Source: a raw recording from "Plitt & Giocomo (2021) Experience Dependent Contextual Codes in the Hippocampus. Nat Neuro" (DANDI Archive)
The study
The authors image hippocampal CA1 in head-fixed mice running virtual linear tracks whose appearance is blended between two extremes (morph 0 and 1), and ask how prior experience shapes the coding of position and context. 'Rare morph' mice trained largely on the extremes; 'frequent morph' mice saw all morphs equally often.

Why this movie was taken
One of many sessions, not chosen for its content. Awake male rare morph mouse R1 (CaMKII-cre), CA1 pyramidal cell layer, two-photon; GCaMP6f in excitatory neurons brightens as calcium rises with firing. Left: fluorescence. Right: same field, rise above each pixel's clip median divided by local noise; bright spots are active cells, fine speckle is noise. 140 frames, 0-44.95 s, about 0.32 s apart (5 raw frames averaged), binned 2x2, rigidly aligned, smoothed over neighbouring frames, so fast events are blurred. Scale not recorded. Laps: morph 1, 2.8-18.2 s; morph 0, 19.9-35.6 s; morph 0.5, 37.3 s to past the end. Rewards: 11.9 s (315 cm), 27.6 s (296 cm). Licking: 8.5-15.3, 25.4-31.9, 41.8-44.6 s. Slowest (about 1 cm/s) around 12-14 and 28-30 s.

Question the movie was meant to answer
Which cells become active, when, and does activity vary with track position, running, reward or morph?

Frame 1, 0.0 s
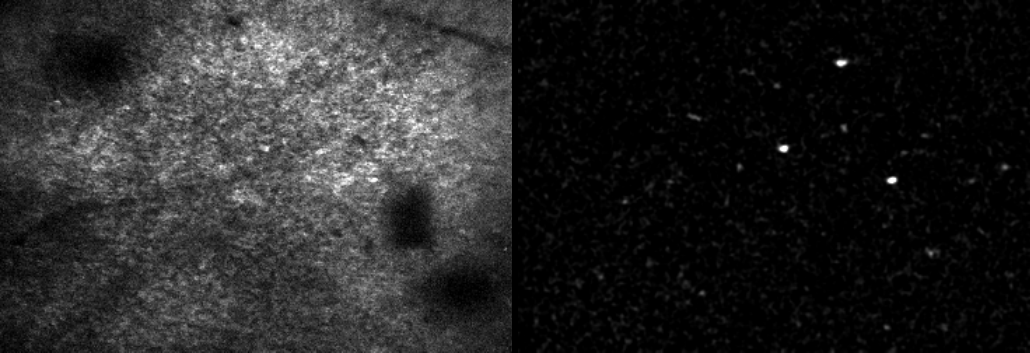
CA1 pyramidal neurons, packed side by side in a thin sheet of cell bodies, each combine input from CA3 and entorhinal cortex and fire only when enough of it converges. In a running mouse many act as place cells, each firing over a limited stretch of track, so an ensemble signals position. Local inhibition, unlabelled here, helps keep most cells silent at any moment. Spikes open calcium channels, and GCaMP6f reports the calcium rise, which outlasts the spikes by hundreds of milliseconds. The experiment asks whether these ensembles also separate or blend contexts when the track is morphed, in a mouse that has mostly known the two extremes.

The sheet is now sparsely active: baseline fluorescence shows a dense, finely grained layer, interrupted by dark patches and a thin dark line that are probably blood vessels or their shadows, yet only three compact, soma-sized spots stand far above their own medians. They lie well apart among silent neighbours, as expected if neighbouring CA1 cells need not share tuning. A few fainter spots may be weak or decaying transients. The morph 1 lap has not begun, so this firing cannot yet be assigned to a place on it; the three cells may be carrying over activity from before the clip.

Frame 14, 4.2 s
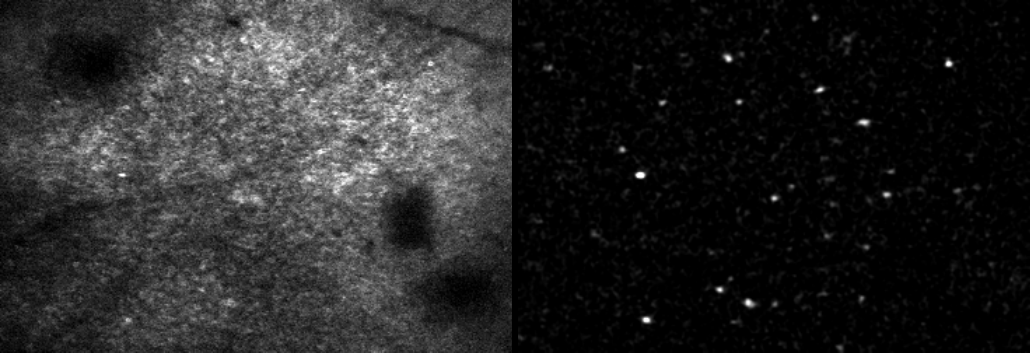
The ensemble hands over from one small group of CA1 cells to another, and the active group grows as the morph 1 lap gets under way. Of the three opening cells, two fade within about a second, which fits decaying calcium, as the earlier note suggested. The third stays bright to 1.9 s, longer than GCaMP6f normally takes to decay, so it probably kept firing. Only three or four cells stand out in the second before the lap, and at least two of them are already bright by 2.3-2.6 s, so recruitment begins slightly before the track does. More appear at 3.2 s and 3.6 s, and about a dozen scattered somata are active by 4.2 s, mostly different from those at 3.6 s. Some brighten from faint to strong between 2.9 and 3.6 s and are gone by 4.2 s.

This quick turnover is what place cells would produce as the mouse crosses successive short fields, about 66 cm into the track by 4.2 s. The track cues may help recruit them, but the mouse is also speeding up, from a mean of 34 cm/s in the first two seconds to 55 cm/s by 4-6 s, and arousal at lap onset could do the same. One pass cannot separate these.

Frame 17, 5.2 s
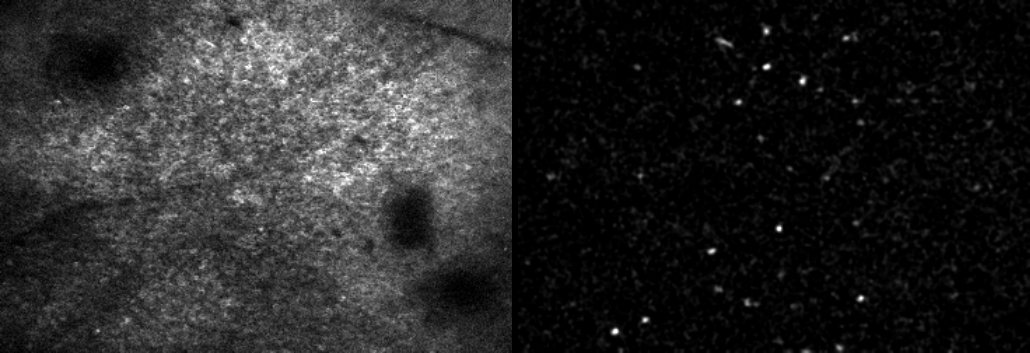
CA1 activity keeps passing from cell to cell as the mouse moves further into the morph 1 lap, but the active group stops growing. Most of the cells bright at 4.2 s hold through 4.5 s, then dim and are faint or gone by 5.2 s, a pace that fits GCaMP6f signal decaying after spiking slows or stops. Their replacements start at different times. One soma is faint at 4.2 s, strong at 4.5 and 4.9 s, and fading by 5.2 s, probably a short burst of spikes. Another rises by 4.5 s, and several others, widely scattered, become strong only at 5.2 s.

These staggered starts favour successive place fields over one synchronized arousal burst at lap onset, though changing speed could also recruit cells at different times. A thin streak near the upper edge at 5.2 s is too elongated for a typical soma. It may be an active dendrite or a residual motion artefact. Only a repeat on a later lap can show whether this order follows position.

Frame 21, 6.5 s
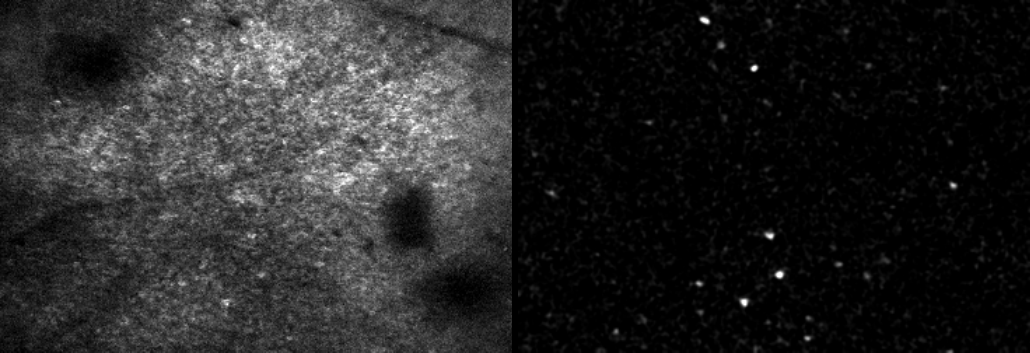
CA1 replaces most of its active group again as the mouse runs on through morph 1. Nearly all the cells bright at 5.2 s are faint or gone by 6.5 s, and a somewhat smaller set of about half a dozen strong somata stands in their place. The newcomers arrive in sequence: one ramps up from 5.2 s and three others are evident by 5.8 s, all four still bright at 6.5 s, while another only strengthens over the last frames.

In two places a cell brightens right beside one that is fading. Both members of each pair are briefly visible together, so these are separate cells rather than one cell shifted by motion. This fits neighbours with different place fields, though brief bursts unrelated to position would look similar. Sustained signals probably mean continued spiking, and shorter ones brief bursts.

The streak noted earlier strengthens at 5.5 s, then shrinks to a fading patch. Lasting about a second, it is more likely real activity, in a dendrite or adjoining cells, than a motion artefact.

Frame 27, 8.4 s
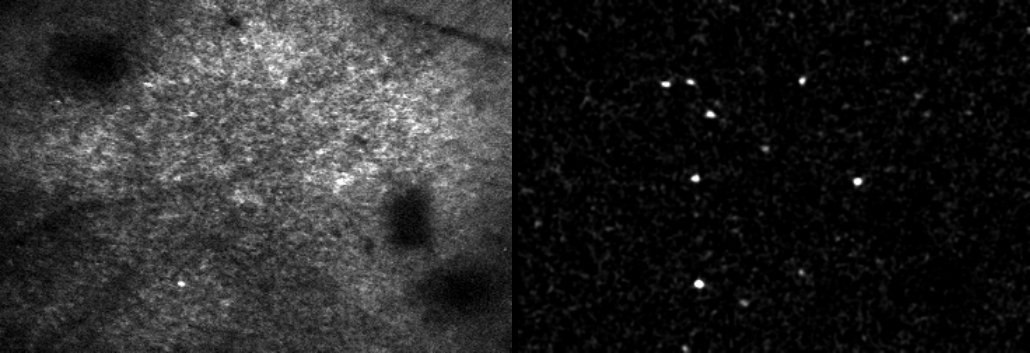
CA1 hands activity to another set of cells, with overlap rather than a clean switch. The strong cells of 6.5 s are almost all faint or gone by 8.4 s, but on different schedules. Some fade within a few frames, while one soma grows until about 7.1-7.4 s and then declines. New cells join from 6.8 s onward, so the active group swells to about a dozen at 7.4-7.8 s before thinning to about seven strong cells.

One neuron behaves differently: it brightens at 6.8 s, dims slightly, then climbs again to be among the strongest signals at 8.1-8.4 s. A second rise cannot be passive calcium decay, so it probably fired a further burst, perhaps on successive theta cycles within one broad field or in two nearby fields.

The staggered, overlapping timing again fits place fields that overlap along the track. Licking starts at 8.5 s, so most of the newcomers were recruited before it. One that appears only in the last frame cannot be separated from lick onset, because smoothing spreads its rise backwards. Reward anticipation or slowing, already under way, also remains possible.

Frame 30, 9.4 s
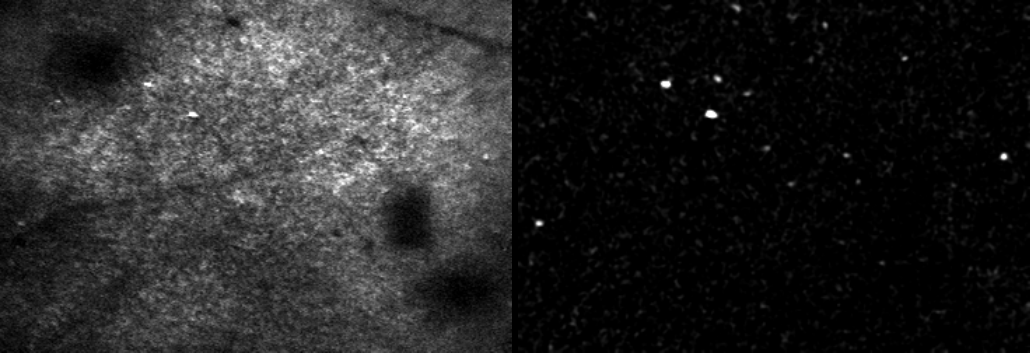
CA1 shrinks its active group to about four strong cells as the mouse starts licking at 8.5 s, with no population surge. Five of the seven strong cells of 8.4 s fade to faint or nothing by 9.4 s. The one whose second burst was noted earlier dims steadily from 8.7 s, as expected if spiking stopped and calcium was cleared.

The other two outlast this decay, both staying bright, so they probably keep spiking. One was strong by 8.1 s, before licking, so licking did not start it. The other was silent at 8.1 s and rises as licking begins, so a link to licking cannot be excluded for that cell. Two distant, previously quiet cells join in turn, one clear at 8.7 s and the other at 9.1 s, while a third rises more weakly near those two persistent cells.

The newcomers could have place fields here, about 265-280 cm along the track, or respond to licking or reward approach. The thinning coincides with slowing before reward, from a mean of 41 cm/s at 6-8 s to 17 cm/s at 8-10 s, but this single approach cannot show that slowing caused it.

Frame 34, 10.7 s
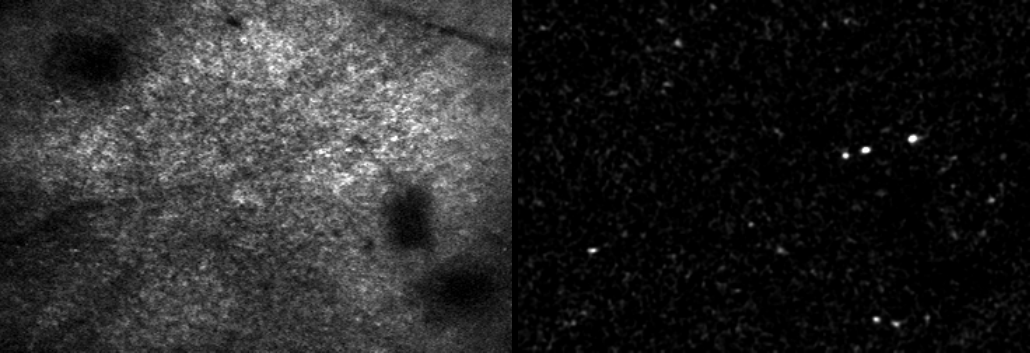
CA1 lets go of the cells that spanned lick onset and recruits a new small set while the licking bout continues and before reward at 11.9 s. The two persistent somata stay bright at 9.7 s, then fall towards faint by 10.0 s, as expected if their firing ended and calcium cleared. Both stopped while licking went on, and one had started before it, so neither simply follows licking; fields ending here, or a change in speed, fit better. The two newcomers at opposite edges of the field also fade, one sooner than the other.

Three cells in one neighbourhood take over in turn: the first is strong at 9.7 s, and the second and third by 10.3 s. The first is already weakening at 10.7 s, when one distant soma and weaker cells elsewhere also join. That stagger probably reflects overlapping place or reward-approach fields. Their closeness may be chance, since dense two-photon recordings in freely moving mice found no topography of place in CA1 (PMC12933062). Activity dips to about two strong cells at 10.0 s, then partly recovers, so it is not simply shutting down before reward.

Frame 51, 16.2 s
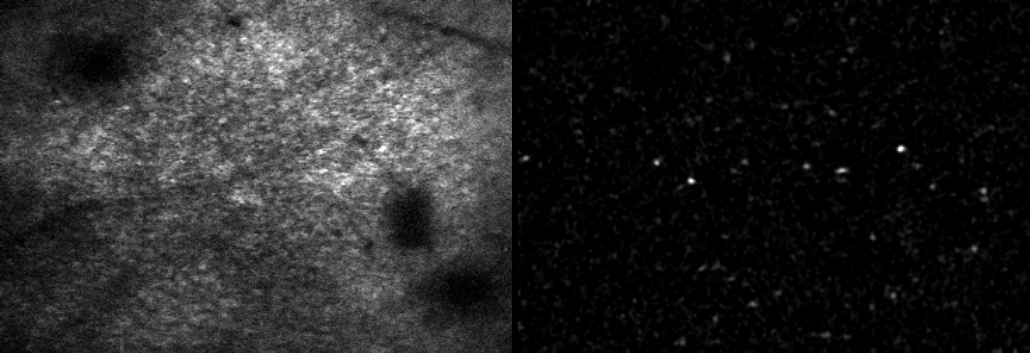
CA1 recruits a near-synchronous group just after reward, then falls quiet while the mouse is almost stationary and still licking. Two of the three neighbouring cells are gone by 11.6 s and the third is fading. Another cell, faint at 10.7 s, is strong by 11.0-11.6 s, before reward at 11.9 s, and stays bright at 12.6 s, so reward did not start it. About half a dozen other somata then rise together at 12.0-12.3 s, several of them in one neighbourhood, and fade within about a second. Reward delivery and the mouse coming to a stop (mean about 1 cm/s at 12-14 s) coincide here, so these could be reward-related cells, place cells for the stopping point, or a synchronous ensemble such as those in sharp-wave ripples, which the smoothing cannot resolve.

Nearly all are faint or gone by 13.6 s, and only one clear cell remains at 14.2 and 15.2 s, a different one each time. As licking continues until 15.3 s, licking alone does not drive activity. A small, mostly new set appears at 16.2 s as running resumes, although movement may add to its fainter streaks.

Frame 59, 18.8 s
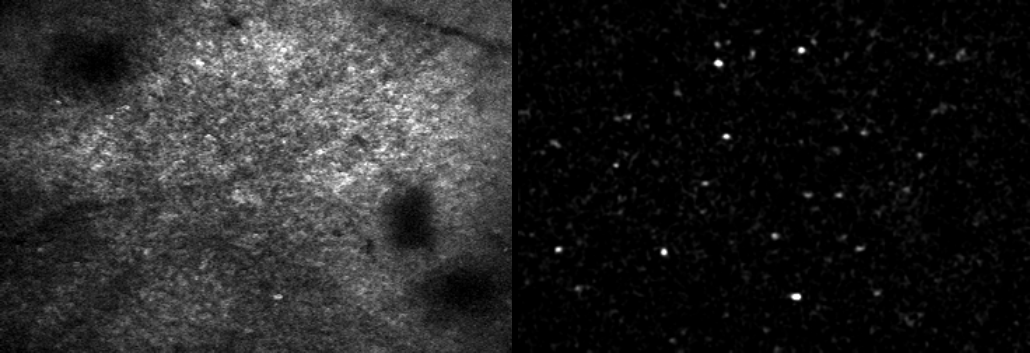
CA1 becomes more active again after the quiet period around reward, passing activity through brief, successive ensembles to the end of the morph 1 lap and into the gap after it. Two strong cells at 16.2 s give way to about four mostly different ones by 17.1 s. Licking has stopped, so it cannot drive this recovery; renewed running through fields late on the track probably does.

Two adjoining cells (or a soma and its process) strengthen together at 17.5 s, with the brighter signal switching between them by 17.8 s, as overlapping bursts would produce. Nearly all the strong cells of 17.8 s are faint or gone by 18.4 s.

The lap ends at 18.2 s without silencing the sheet: five scattered somata are evident at 18.4 s and about six are strong at 18.8 s. One was already faintly active at 17.8 s, so lap end did not recruit it. The others could mark the track's end, the scene change or continued running; the smoothing blurs their exact onset.

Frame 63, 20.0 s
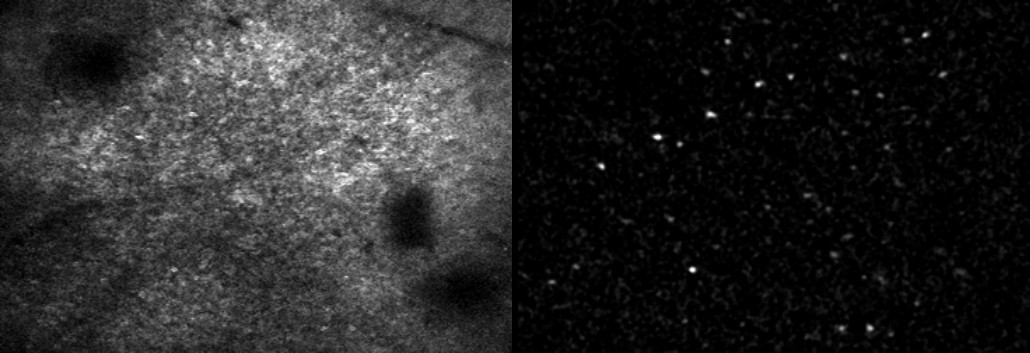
CA1 replaces its ensemble almost completely during the gap between laps, so sequential firing does not require a track lap. All six somata that were strong at 18.8 s are faint or gone by 19.4-19.7 s, most of them dimming at different rates. Two cells that were faint at 18.8 s peak around 19.1-19.4 s and then fade. Two near neighbours become strong together by 19.4 s, but one dims sooner, so they probably fire separate bursts. Others strengthen at 19.7 s, including cells far from this group.

Morph 0 begins only at 19.9 s, and most cells bright at 20.0 s were already active, so they cannot be assigned to its track. Two somata become clear only at 20.0 s and could respond to the new scene, although smoothing blurs their onset. The second before morph 1 was quieter, with three or four strong cells, and essentially none of that earlier gap's cells are active here. The mouse ran faster in this gap, at about 67 cm/s against 34-45 cm/s before morph 1, so running could explain the busier gap. Elapsed time or distance, or internally generated activity, remain possible too.

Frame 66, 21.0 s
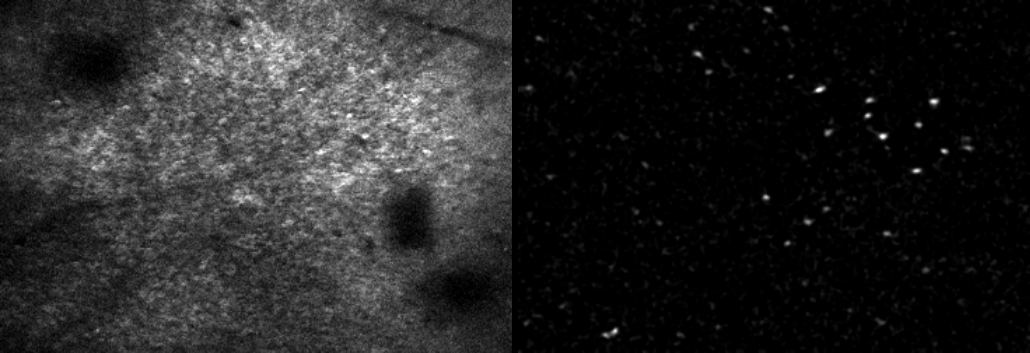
CA1 recruits a new ensemble in the first second of morph 0, much as it did when morph 1 began, but this time most of the strong recruits lie in one neighbourhood. Most cells bright at 20.0 s fade by 20.4 s. Two hold until then and dim by 20.7 s, consistent with firing that began before the lap and then stopped. Another, already visible at 20.0 s, stays strong to 20.7 s, and a cell that appears at 20.4 s peaks with it. Both decline by 21.0 s, so a brief early group bridges the transition.

About eight somata close together then become evident, mostly faint at 20.7 s and strong by 21.0 s, about 75 cm along, with one or two touching somata far away. Their near-synchrony is less sequence-like than earlier turnover. They lie closer together than random draws of active cells, but CA1 place cells show no known topography (PMC12933062), so chance is still possible. The tissue between them neither shifts nor sharpens, so a patch moving into focus is unlikely, and mean running speed stays at 65-67 cm/s across the transition. They could share a field near the track start or respond to the new scene. At least one, at the cluster's edge, also fired at a similar position in morph 1 (4.2-4.5 s), so it does not prefer morph 0; most of the others were silent there.

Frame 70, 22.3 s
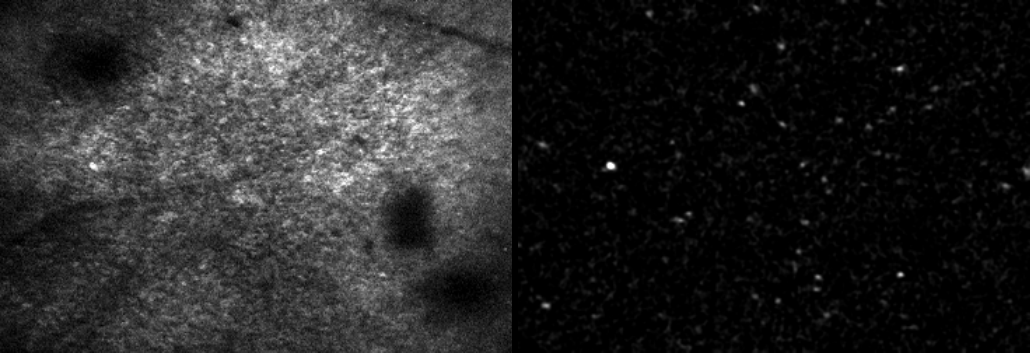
CA1 lets its clustered early-lap ensemble collapse and narrows to one or two strongly firing cells as the mouse moves on through morph 0. Most of the clustered somata weaken by 21.3 s and are faint or gone by 21.7 s, as are the two touching cells far away, which fits a brief shared burst followed by calcium clearance. One central member instead strengthens at 21.3 s and lasts until 21.7 s, as independently firing cells would do and a patch moving in and out of focus would not.

Two cells then take over in turn. One below the cluster, faint at 21.0 s, is strong from 21.3 to 22.0 s and then fades. A distant soma, faint at 21.3 s, stays strong from 21.7 to 22.3 s and stands out even in raw fluorescence, so it probably fires a sustained burst. Only weaker newcomers join by 22.3 s.

This handover again resembles successive place fields. Activity is sparser than in morph 1 at the same place: about six cells are active here at 153 cm, against about a dozen there, with the mouse running at broadly similar speed. Position therefore does not explain the difference; context or chance might.

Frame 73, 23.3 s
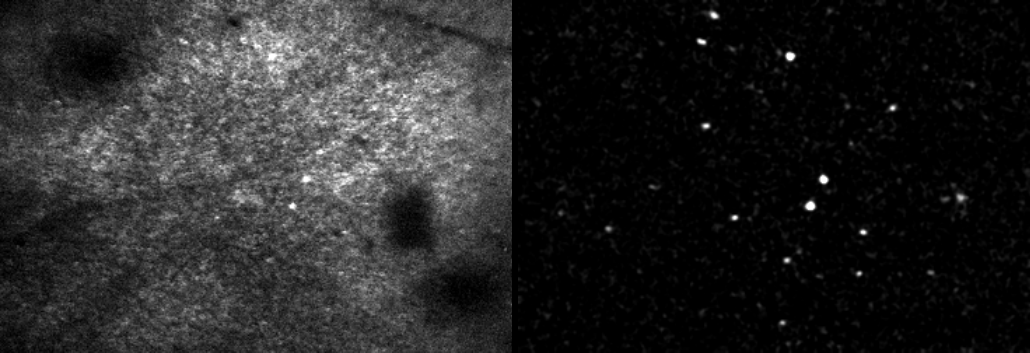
CA1 rebuilds a broader ensemble by adding cells one after another as the mouse moves further into morph 0, so the sparser activity noted at 22.3 s was only a brief dip. The sustained distant cell dims at 22.6 s and is gone by 23.0 s, as expected once its spiking stops. A central soma, barely detectable at 22.3 s, is already strong at 22.6 s and holds to 23.3 s, while one higher in the field builds more slowly to strong by 23.0 s. A near neighbour of the central soma appears at 23.0 s and is among the brightest at 23.3 s, when several scattered cells also strengthen. Two weaker cells, visible at 22.6 s, fade over the same interval.

The stagger resembles overlapping place fields, here about 155-200 cm along, more than one shared burst. Acceleration is not the cause, since the mouse is slowing from a mean of 65 to 41 cm/s. Almost none of the cells active over this stretch in morph 1 come back, as expected if the two extremes use separate maps, though single passes vary. Licking starts only at 25.4 s, so it cannot drive this rise. A faint elongated signal, clearest at 22.6-23.0 s, may be an active dendrite.

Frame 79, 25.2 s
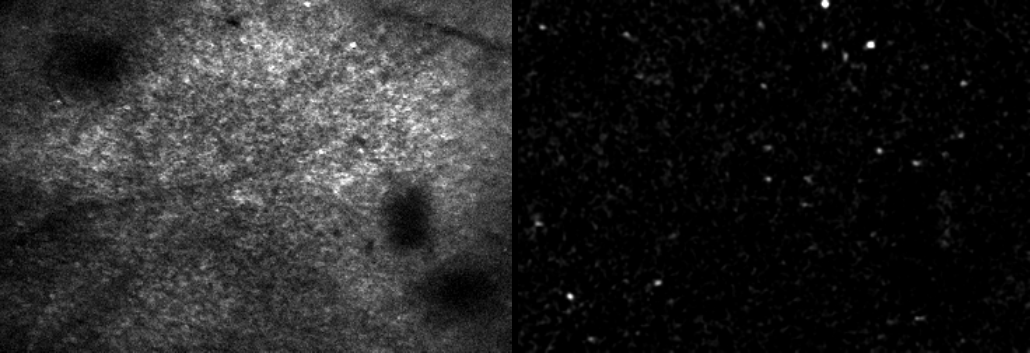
CA1 lets its broad mid-lap ensemble run down cell by cell, leaving only a few strongly active somata just before licking begins at 25.4 s. The two central neighbours end separately: the earlier one dims from 23.6 s and is nearly gone by 23.9 s, whereas the later one stays strong to 24.3 s before collapsing. The longer signal probably means continued spiking, and the staggered endings argue against one inhibitory shutdown.

Replacements are fewer and mostly weaker. One cell peaks at 23.9 s beside a fading soma, and another nearby follows at 24.6 s. A soma at one edge of the field rises by 24.6 s and lasts to 25.2 s, when a cell near it becomes strong within about a frame, probably a fresh burst.

Morph 1 activity thinned around lick onset, but here thinning comes first, so licking cannot be its cause. Slowing, or fewer place fields along this stretch, could explain it.

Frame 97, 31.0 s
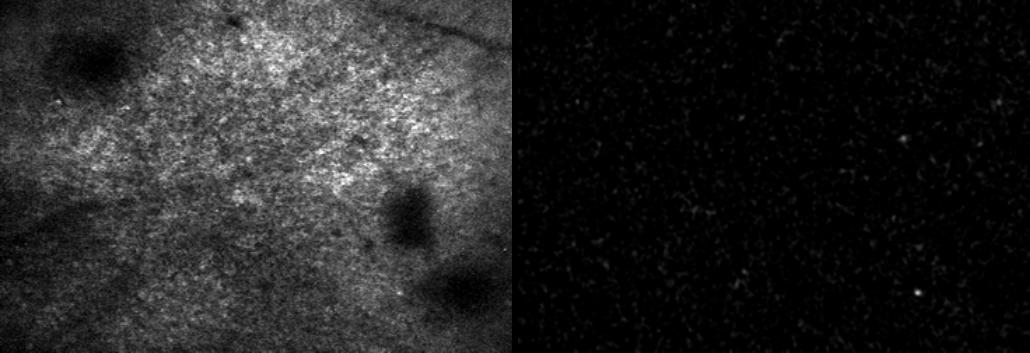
CA1 falls nearly silent after reward for the second time, so the post-reward quieting seen in morph 1 recurs in morph 0. On the way in, one of the two cells bright near the field's edge at 25.2 s stays strong past lick onset to 26.2 s, then is gone by 27.2 s. Another, weak before licking, strengthens by 26.2 s and lasts to 27.2 s, when several scattered somata join. Around reward at 27.6 s these give way to a small set, including two touching somata. One member was already faint at 27.2 s, so reward did not start it. None of the strong cells from around the first reward returns, so no shared reward ensemble appears here.

By 29.1 s only one cell is strong. It stays so from 28.8 to 30.7 s and dims by 31.0 s, too long for passive decay, so it probably kept firing while the mouse barely moved; two or three others flicker for a frame or two. The same cell was silent around the first reward and fired only weakly near the end of morph 1, so it is not a general reward or stopping signal, though it could mark this stop in this context. Licking continues throughout, so it cannot sustain the wider ensemble. Loss of running-related drive is the likeliest cause of the silence, but slowing and reward coincide on both laps.

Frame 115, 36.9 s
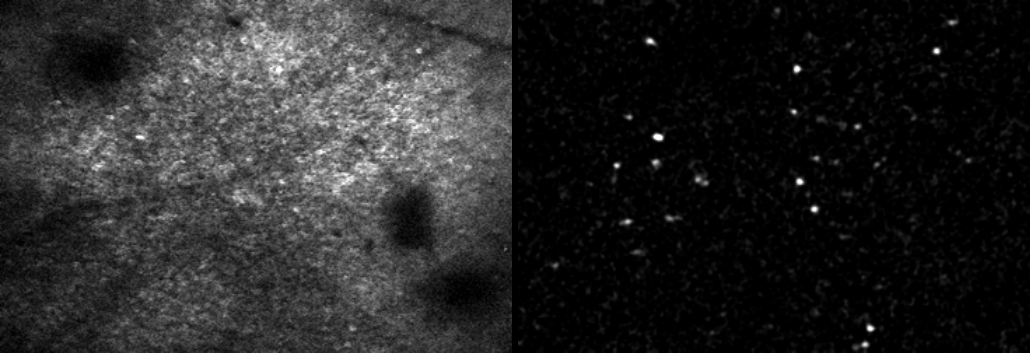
CA1 comes back from its post-reward silence once the licking bout ends, as it did in morph 1. The last active cell is gone by 32.0 s, leaving no strong somata. By 33.0 s, just after licking stops at 31.9 s, about half a dozen scattered cells are strong. On both laps the quiet outlasts the slowest phase and lifts near the end of licking, as the mouse speeds up again (7 to 43 cm/s here), so renewed running after reward consumption probably restores drive, though these factors remain entangled.

The ensemble then turns over: nearly all the cells of 33.0 s are replaced by 34.0 s, including two touching somata that fire together, and only two or three other cells are strong at 34.9 s.

Activity grows again around the end of the lap at 35.6 s and reaches about eight strong somata by 36.9 s, before morph 0.5 begins. A busy gap thus follows both completed laps. It is also partly the same gap: two of the strong somata at 36.9 s, and two weaker ones, also fired in the earlier gap (18.8-20.0 s), each within about 0.6-1.9 s of the lap's end. Such a repeat is hard to ascribe to random firing. These cells probably mark a recurring stage between laps, set by distance run, time or the coming track start, although most gap cells do not repeat.

